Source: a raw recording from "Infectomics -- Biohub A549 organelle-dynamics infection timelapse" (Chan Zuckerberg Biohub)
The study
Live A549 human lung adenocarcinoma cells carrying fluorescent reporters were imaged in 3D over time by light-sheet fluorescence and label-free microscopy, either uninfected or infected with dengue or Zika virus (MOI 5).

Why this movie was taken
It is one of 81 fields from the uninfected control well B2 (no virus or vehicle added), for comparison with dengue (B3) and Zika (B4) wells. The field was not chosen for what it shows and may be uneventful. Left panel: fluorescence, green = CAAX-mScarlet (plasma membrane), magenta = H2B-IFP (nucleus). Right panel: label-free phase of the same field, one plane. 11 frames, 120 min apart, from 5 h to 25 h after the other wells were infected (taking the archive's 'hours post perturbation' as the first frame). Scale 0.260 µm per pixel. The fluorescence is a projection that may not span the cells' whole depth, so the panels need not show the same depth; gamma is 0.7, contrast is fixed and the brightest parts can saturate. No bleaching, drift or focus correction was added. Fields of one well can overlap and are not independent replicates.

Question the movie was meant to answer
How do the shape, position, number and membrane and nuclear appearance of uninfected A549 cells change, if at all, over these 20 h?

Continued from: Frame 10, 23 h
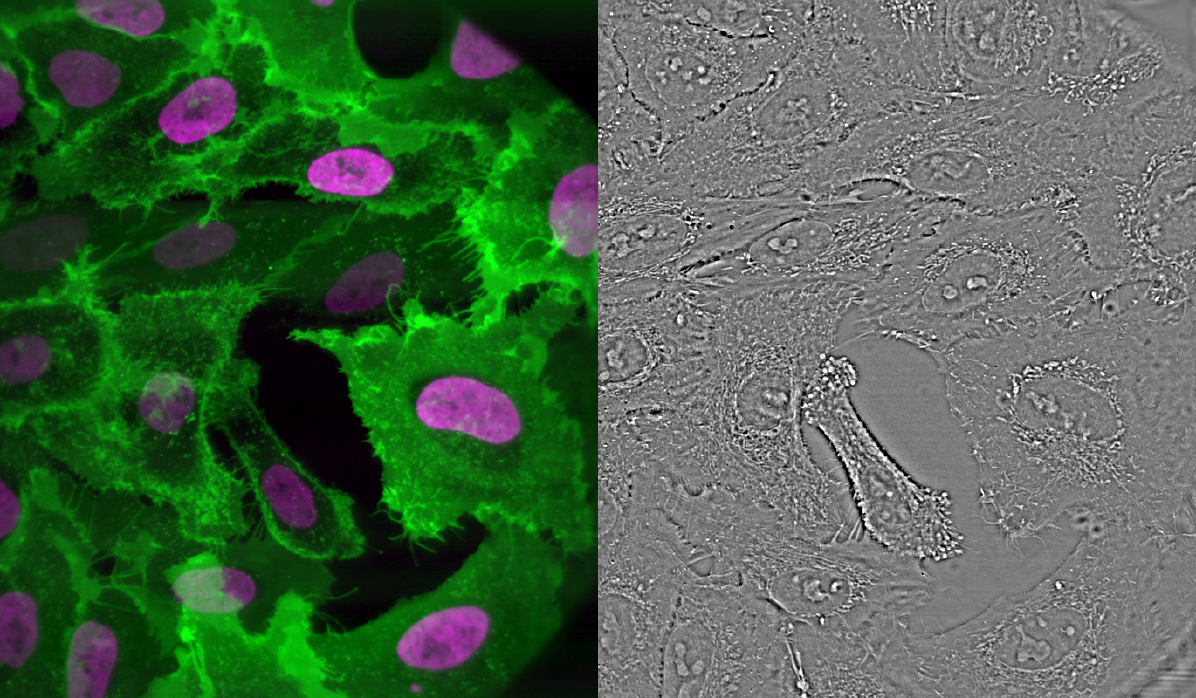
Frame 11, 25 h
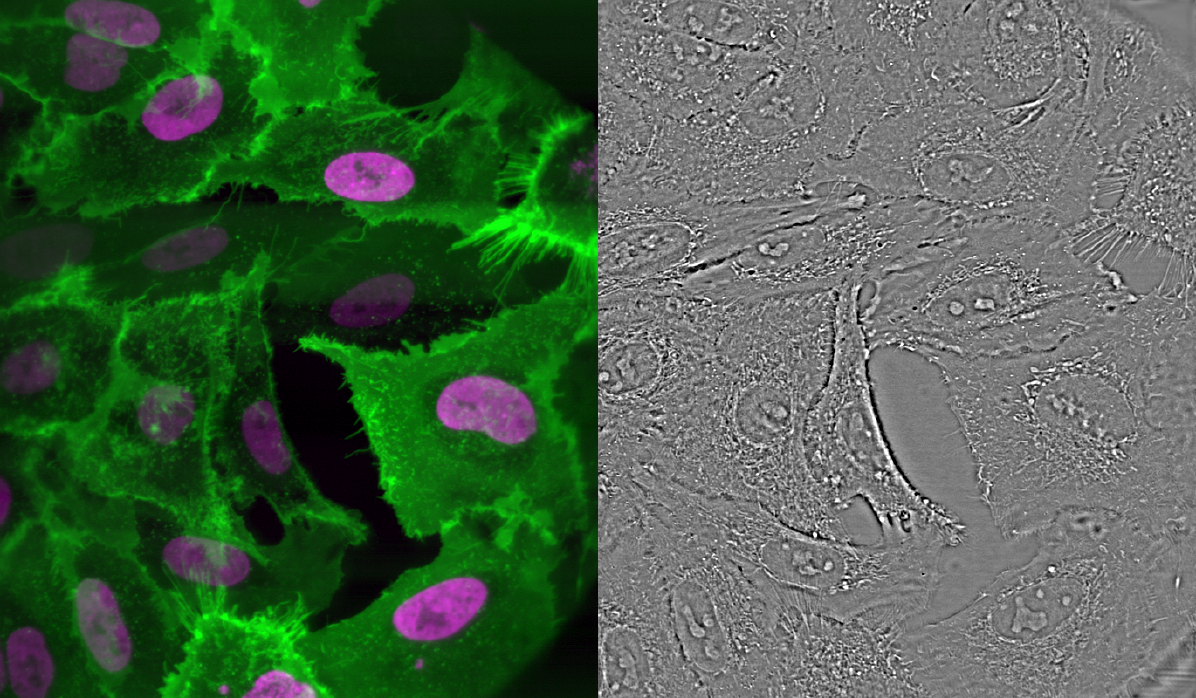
The upper right-hand cell has pulled in sharply and is possibly rounding for division. It leaves dense combs of probable retraction fibres on its neighbours and a wider gap beside the dim bridging cell. Its visible chromatin, interphase-like at 23 h, is now faint and split into clumps, and phase shows no nuclear outline, which could mean condensation. But the field edge cuts off the nucleus, and interphase cells that lose adhesion also round up and leave such fibres (PMC10165398). Non-mitotic retraction, early death or partial loss from the imaged depth remains possible.

The strongly labelled cell at the lower edge has also withdrawn its lobes from the immigrants, leaving combs over them. Its bright nucleus has entered the field, with a small separate chromatin body nearby.

The leading immigrant cell has re-spread along the spike-tipped left-hand cell. Its narrow tip now reaches the dim cells and its nucleus has moved about 17 µm the same way, so the upper end leads. Its broad rear has enclosed a small hole, and its smooth concave side suggests tension.

Over 20 h, crawling, immigration and reversible contacts dominated. Neither division nor death was confirmed, though two-hour sampling could miss either.

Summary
A549 cells crawl by pushing out membrane-rich lamellae, gripping substrate and neighbours, and probably contracting their rear. Here they turned a sparse, gap-filled sheet into a nearly continuous one: open substrate fell from about a third of the field to about 3%, shrinking fairly steadily. From 5 to 11 h, the cells rearranged individually: protrusions extended and collapsed, contacts sheared, and withdrawing cells left probable retraction fibres on neighbours. By 13–15 h, a weakly labelled cell had bridged the central gap. A third dim nucleus at 15 h was probably an arrival, since both earlier dim nuclei kept their size.

At 17 h a group of cells entered from the lower left. Its leading cell extended an arm by 19 h, bridged the remaining gap at 21 h, released its far attachment by 23 h, and re-spread along a neighbour by 25 h, its nucleus moving about 17–22 µm per interval. From 21 h a strongly labelled cell pushed lobes over the immigrants from the lower edge. At 25 h it and an upper right-hand cell had both pulled in sharply. Closure was thus piecemeal, with local reversals, and a narrow gap remained.

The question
Partly answered. Shape and position changed clearly: compare 5, 15, 21 and 25 h. Visible nuclei rose modestly, from about 15 to 18–19 including those cut by edges; arrivals at 17 h explain much of this better than growth. Division and death rates cannot be determined, because two-hour sampling could miss either and cells cross the borders. The best division candidates are the upper-left pair at 21 h and the contracting edge cell at 25 h; neither is proven. Seven nuclei followed throughout enlarged by about 15–75% in projected area, which fits flattening or interphase growth. H2B signal fell fastest from 5 to 7 h in this and three other control fields, more like bleaching or illumination than chromatin change. The brightest CAAX also faded in control fields, but perinuclear CAAX fell in some cells and rose in others. One field cannot define the well's baseline, and projection limits intensity comparisons.

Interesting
1. Chromatin bodies persisted beside some nuclei: a bud on the upper cell through 19 h, partly cut by the field edge at times, a separate body in the upper-left cell at 5–19 h, and another beside the lower-right nucleus at 13–25 h. They could be nuclear buds or micronuclei arising from chromosome missegregation. Persistence is fairly certain, origin is not. Lamin, centromere and cGAS staining would help, since ruptured micronuclei can activate cGAS–STING signalling (PMC8080619) and could confound infection comparisons.

2. The leading immigrant's bridge failed between 21 and 23 h. Tension may have outgrown its far adhesion; this is moderately likely, but voluntary turning also fits. Faster imaging with paxillin and myosin reporters, laser cutting and myosin inhibition could distinguish them.

3. Withdrawing cells left membrane combs over neighbours at 11 and 25 h, suggesting that they crawl over one another or adhere strongly. The combs are clear; retraction fibres are probable, and active filopodia remain possible. Combs alone do not show mitosis, since interphase cells rounding after adhesion loss leave them too (PMC10165398). 3D actin imaging and mixed-colour cells could reveal their origin and any membrane transfer.

